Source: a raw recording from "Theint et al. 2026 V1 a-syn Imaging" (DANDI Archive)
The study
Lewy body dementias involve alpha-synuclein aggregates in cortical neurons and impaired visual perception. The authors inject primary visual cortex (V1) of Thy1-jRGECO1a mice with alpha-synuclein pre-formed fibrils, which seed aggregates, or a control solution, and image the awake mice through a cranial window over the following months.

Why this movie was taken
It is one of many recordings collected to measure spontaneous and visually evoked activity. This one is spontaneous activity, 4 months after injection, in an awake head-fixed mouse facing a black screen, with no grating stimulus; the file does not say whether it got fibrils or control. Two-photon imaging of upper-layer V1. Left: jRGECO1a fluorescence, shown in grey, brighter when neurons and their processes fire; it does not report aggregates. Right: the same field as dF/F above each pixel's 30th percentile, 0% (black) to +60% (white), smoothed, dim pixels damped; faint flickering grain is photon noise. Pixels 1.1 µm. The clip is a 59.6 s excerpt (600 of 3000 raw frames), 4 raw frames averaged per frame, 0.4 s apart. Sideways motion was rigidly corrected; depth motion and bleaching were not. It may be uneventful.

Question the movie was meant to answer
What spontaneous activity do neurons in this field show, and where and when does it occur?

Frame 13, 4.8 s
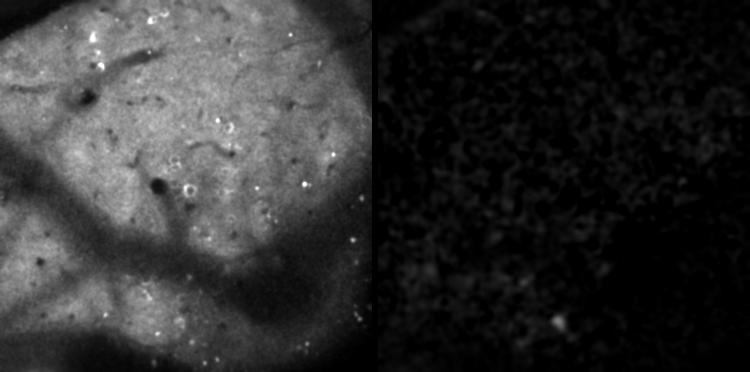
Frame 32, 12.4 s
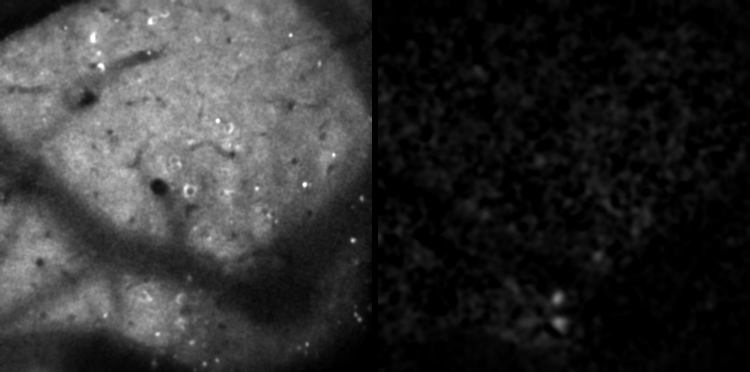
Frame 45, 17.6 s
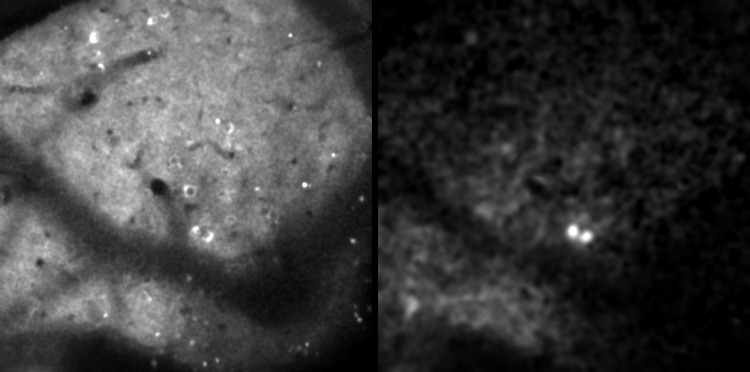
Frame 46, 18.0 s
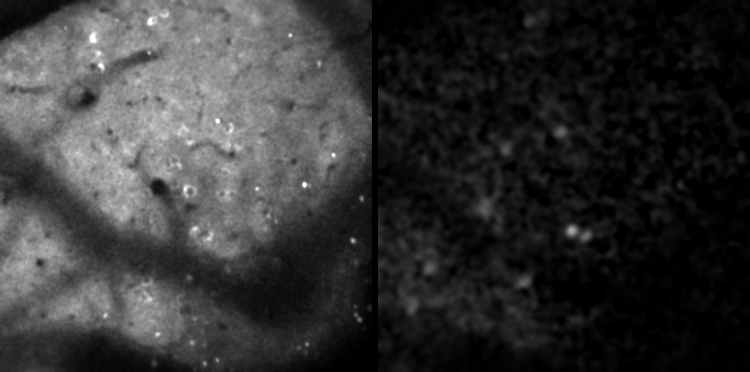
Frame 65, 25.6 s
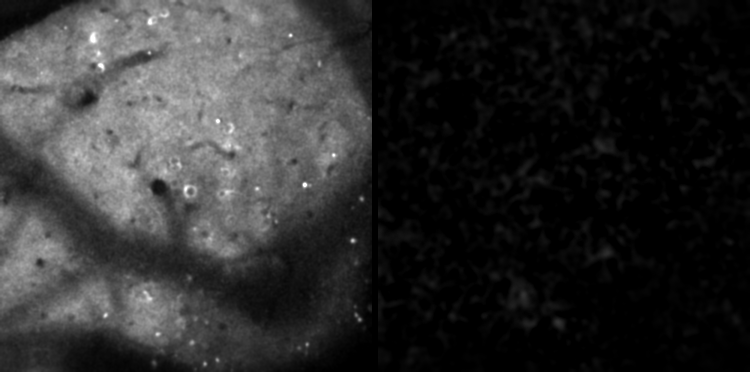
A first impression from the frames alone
Neighbouring neurons burst together, then alternate. Seen: both cells approach the top of the scale at 17.6 s and fall by about half at 18.0 s. One rises again at 18.4 s while its neighbour falls, and the neighbour dominates at 19.2 s. Depth movement should not easily raise one cell and lower another about 15 µm away, then reverse. Inference: shared drive starts the event, followed by partly independent or competing spiking, perhaps through local inhibition.

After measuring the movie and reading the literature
Two adjacent neurons peak together, then apart
Once in one minute, two neighbouring neurons in a mouse's visual cortex brightened together and then peaked again at different times, a pattern that chance timing can explain and that is not evidence that one silences the other.

What failed comes first. Neither half of the interpretation passes a test. Joint onset is not beyond chance: shifting one cell's events in time gives a coincidence in 7-17% of shifts. Alternation is not beyond chance either: a single later burst in A and a two-frame burst in B would miss each other about 60% of the time. Tests on raw 10 Hz traces and the full recording could not be run.

The event itself is real: 1 event in 1 pair. At 17.6 s two cell bodies beside the large vessel brighten together, to +0.58 and +0.51 dF/F after neuropil subtraction (lower limits, as some pixels clip). A peaks again at 18.4 s (0.54, when B is 0.18) and B at 19.2 s (0.64, when A is 0.23). Noise is about 0.04. The bodies are 17-20 µm apart, have separate footprints, and keep the pattern after unmixing. Movement does not explain it: static puncta, registration and centroids are quiet, although sharpness is slightly raised at 17.6 s. Averaging four raw frames could make unequal burst onsets look simultaneous, but cannot create peaks 0.8 s apart.

Is turn-taking common? Across six movies, close pairs (12-30 µm) with later rises in both cells failed to overlap in 1 of 2, 2 of 3 or 2 of 9 cases, depending on the assumed indicator decay, against 1.2, 2.0 and 5.5 expected by chance. In more distant pairs non-overlap is well below chance (52 of 138, 93 expected), though shared signal may inflate that. With fast decay both cells also cross threshold together at 19.2 s, so 'alternate' is too strong even for this pair.

What may be said for shared input is a neuropil rise of 15% at the onset frame and the second-highest field mean of the clip; against, only 3 of 14 detected cells start there. The pair barely correlates at other times (0.11-0.21). I first argued from published kinetics that both cells kept firing. Isolated events here keep a median 44% per frame, so that argument is withdrawn.

The nearest paper I opened finds that firing of one V1 neuron rarely activates or suppresses neighbours. Nothing is left as new beyond one example. The source paper could not be read, and this mouse's treatment is unknown.

Verdict: real observation, ordinary and chance-compatible; inhibition is untested, not shown.

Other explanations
1. Competition through local inhibition. For: peaks reverse. Against: one event; chance non-overlap about 0.6; B only keeps decaying at A's second rise and never goes below baseline; no excess in close pairs; overlap at frame 49 with fast decay. About 5%, not excluded, since calcium imaging at 0.4 s cannot see inhibition.
2. Truly shared drive of both cells, then independent firing. Compatible with the best explanation; shift test not significant, neuropil rise in favour. Not separable here.
3. Depth or sideways motion. Against: static puncta, registration, centroids. About 2%.
4. Crosstalk or one cell seen as two. Against: separate footprints, dim gap, A:B ratio goes from 3:1 to about 1:3. One spot may be a process or a glancing cut of a soma, undecided. About 3%.
5. Display scaling, clipping or frame averaging. The right panel clips at +60% but the left-panel traces agree. Averaging 4 raw frames (0.4 s) could make unequal burst times look simultaneous at frame 45, but cannot create the separate peaks 0.8 s apart. About 2%.
6. Alpha-synuclein effect. Treatment is not in the file; cannot be assessed. About 3%.

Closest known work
Nearest: PMC5911487 (opened): firing of single L2/3 pyramidal cells in mouse V1, awake and anaesthetised; <0.75% of cells within ~200 µm were activated and a few suppressed. Same area and scale; differs as it is causal stimulation. It makes strong A-B influence unlikely a priori. Nothing is left as new here beyond one unreplicated example.
PMC12894744 (opened): holographic single-cell spikes in awake V1 give positive and negative responders. Same kind of local effect; evoked and trial-averaged.
PMC3794294 (opened): correlation structure of nearby L2/3 V1 neurons; noise correlation higher for similarly tuned pairs. No alternation in the passages read.
PMC6968873 (opened): spontaneous correlated groups in mouse auditory cortex are more compact than chance. Different area.
PMC8643497 (opened): striatal fibril seeding raised whisking-associated pair correlations in S1, with no difference in stationary epochs. Different area, indicator and statistic.
PMC5611364 (opened): neonatal mouse V1 bursts in which neurons are poorly correlated. Different age.
PMC6181368 (opened): Thy1-jRGECO1a half-decay 110-180 ms. Kinetics only.
PMC5766587 (not opened, abstract): anti-correlated superficial and deep ensembles in isolated mouse S1, slow timescales.

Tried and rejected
Lateral and depth motion, duplicated frames, clipping and crosstalk as the cause of the reversal: rejected. Image sharpness is raised at frame 45 (1.12, sd 0.05), which could hint at a small focus change, but static puncta are quiet then. A 0.3 px local shift at frame 50 comes after the reversal. The 'both cells kept firing' argument from published kinetics: withdrawn. Statistical support for shared onset: not found. Same field in other movies of this mouse: not found. The pair detector does recover the known A/B case. Not runnable: sub-0.4 s order, raw 10 Hz traces, the other 2400 raw frames.

